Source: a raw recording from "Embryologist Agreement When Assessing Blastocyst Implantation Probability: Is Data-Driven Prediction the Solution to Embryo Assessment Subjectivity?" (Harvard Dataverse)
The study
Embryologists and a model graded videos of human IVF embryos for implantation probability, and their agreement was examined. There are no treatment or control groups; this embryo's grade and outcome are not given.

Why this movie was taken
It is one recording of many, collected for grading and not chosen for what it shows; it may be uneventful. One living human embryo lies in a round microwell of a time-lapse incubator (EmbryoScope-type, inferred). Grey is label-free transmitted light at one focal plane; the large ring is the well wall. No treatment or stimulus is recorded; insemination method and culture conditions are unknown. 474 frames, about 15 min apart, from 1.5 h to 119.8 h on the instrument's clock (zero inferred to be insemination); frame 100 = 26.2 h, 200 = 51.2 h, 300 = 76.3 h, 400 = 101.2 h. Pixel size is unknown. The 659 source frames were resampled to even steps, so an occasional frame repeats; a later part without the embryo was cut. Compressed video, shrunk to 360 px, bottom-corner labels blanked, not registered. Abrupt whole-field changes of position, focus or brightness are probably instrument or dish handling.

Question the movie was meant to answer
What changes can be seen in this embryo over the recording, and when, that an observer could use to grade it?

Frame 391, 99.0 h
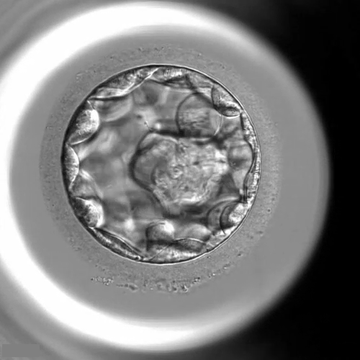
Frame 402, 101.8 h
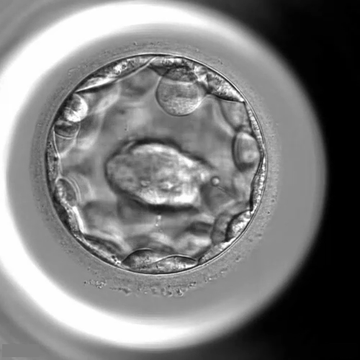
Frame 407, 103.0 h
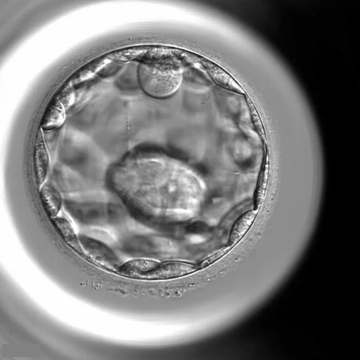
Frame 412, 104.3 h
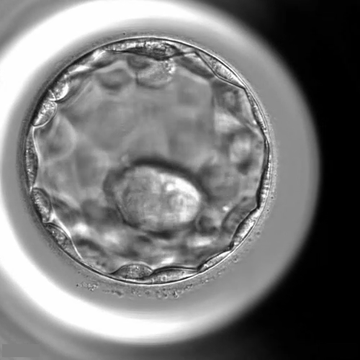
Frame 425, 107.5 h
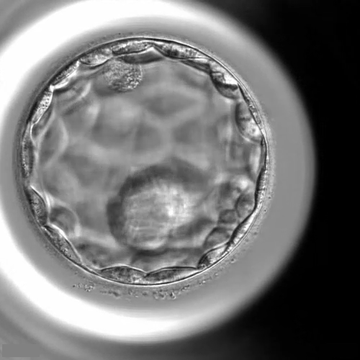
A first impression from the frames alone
Fine beaded strands span the cavity near the inner mass. Seen: after the inner mass leaves the walls, a small bead and fine strand lie between it and one wall, and at about 103.0 h a separate thin, straight beaded line is visible in the cavity above it, fading by 104.3 h. Established: cytoplasmic strings joining inner cell mass and mural trophectoderm are described in human and mouse blastocysts, sometimes with moving vesicles. Inference: these may be such strings, formed either as retraction bridges or as active signalling or traction processes. A feature of this kind is rarely scored and could inform grading. Both ends of the straight strand are not resolved.

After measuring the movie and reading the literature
Known beaded strings link inner mass to wall
As this human embryo's cavity swelled and its inner cell mass pulled off the side walls, two thin lines with small beads lay between the mass and the wall, most likely the cell strings already reported in most human embryos at this stage.

What could not be tested comes first. With one focal plane, 15 min steps and no label, the wall end of the upper line, the nature of the beads, and any tension or signalling remain unknown. Claims below concern two lines in one embryo.

Between about 97 and 104 h the cavity swells and the inner cell mass, at first joined to the side walls by broad bridges, rounds up and comes away. The first reader's two features are both there. The upper beaded line starts at a knob on the inner mass and beats all eight displaced nulls in 12 of 15 frames 398-412, 8 of 11 in the reported window, five of the passes being narrow; it fails in 403, 406 and 412. Afterwards there is one false hit (414), and none in nine frames of 440-472. A beaded line at the same knob is visible from 385, but it is faint in 392-397, so continuity is inferred.

It is not an optical or compression line: its tilt changes, and fitted line and knob shift several pixels between 404 and 405 while the field stays still; patch correlation did not register that shift. Shrinking and compression from 500 to 360 px could still blur widths and create or hide faint beads; resampling can repeat a frame, but no two consecutive frames in 392-419 were identical. No averaging was used to see the lines.

On the right, a tapering bridge in 395-400 is followed by an oblique hairline with a bright bead in 401-403. The hairline beats all nulls in 2 of 5 frames; in 401 and 403 stronger edges nearby beat it. The bead moves outward overall, with small backward steps.

The best account is published cytoplasmic strings (0.85). Formation by stretching fits the bridges and expansion, but I give it only 0.6: the upper line keeps a width of about 2-4 px and merely loses contrast, which goes against my first reading that it thins. New protrusions are not excluded.

In other movies one of three has a convincing thin line (LFFD_7, frame 487); the BLVU_1406 and XIYT_130 candidates may be cell borders.

The nearest paper opened, PMC10366360, reports strings in 169 of 208 human blastocysts, mostly thin, with vesicle-like bodies moving both ways. PMC9366165 found them in 79% of 1,267 transfers and tied them to pregnancy and live birth, so the grading idea is already in print. The dataset record does not mention strings; the source paper could not be opened. Observation confirmed, interpretation partly supported, nothing firm left as new.

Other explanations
1. New active protrusions (filopodia) rather than stretched contacts, still cytoplasmic strings. For: long filopodia described in mouse, as cited by PMC9366165; the upper line does not narrow as stretching would suggest. Against: no growing tip seen; earlier bridges at the same sites. Probability 0.25, within the 0.85.
2. Debris or matrix strand stuck to the ICM. For: composition unknown, wall end unresolved. Against: long straight line rooted at an ICM knob for hours. Probability 0.1.
3. Out-of-focus borders of roof or floor trophectoderm cells. Against: fine, beaded and sharper than the blurred borders in the same frames. Probability 0.04 here; much higher for the BLVU and XIYT candidates.
4. Compression or fixed optical line. Against: tilt changes, line and knob move with field still, no periodic grid. Probability 0.01.

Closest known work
Nearest, PMC10366360 (opened): time-lapse human blastocysts, strings in 169 of 208 (81.2%), 75.7% of them thin, vesicle-like bodies moving both ways (its Figure 3 caption describes this), formation proposed at compaction with elongation by blastulation. Same: system, look, beads, stage. Differs: group statistics, not one embryo's bridges followed. Nothing firm is left as new.
PMC9366165 (opened): 1,267 single blastocyst transfers, strings in 79.08%, linked to clinical pregnancy and live birth; answers the 'could inform grading' point.
Ebner et al. 2020 and Salas-Vidal and Lomeli 2004: not opened, seen only as cited in the two papers above.

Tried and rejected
High-pass display saturated and was uninformative. First line search used a finer step for test than null; repeated with equal steps. Thinning of the upper strand: measured and not found, claim withdrawn. 'Repeats clearly in 2 of 3 movies': tested and narrowed to 1 of 3. Knob finder picks other spots in 400, 402, 403; not used. The circle fit has 1-2 px median residual. Bead speeds not quoted. Link to the collapse near 430-432 cannot be tested in one embryo. Seven literature searches; none of the titles returned was a study of string formation during ICM detachment.

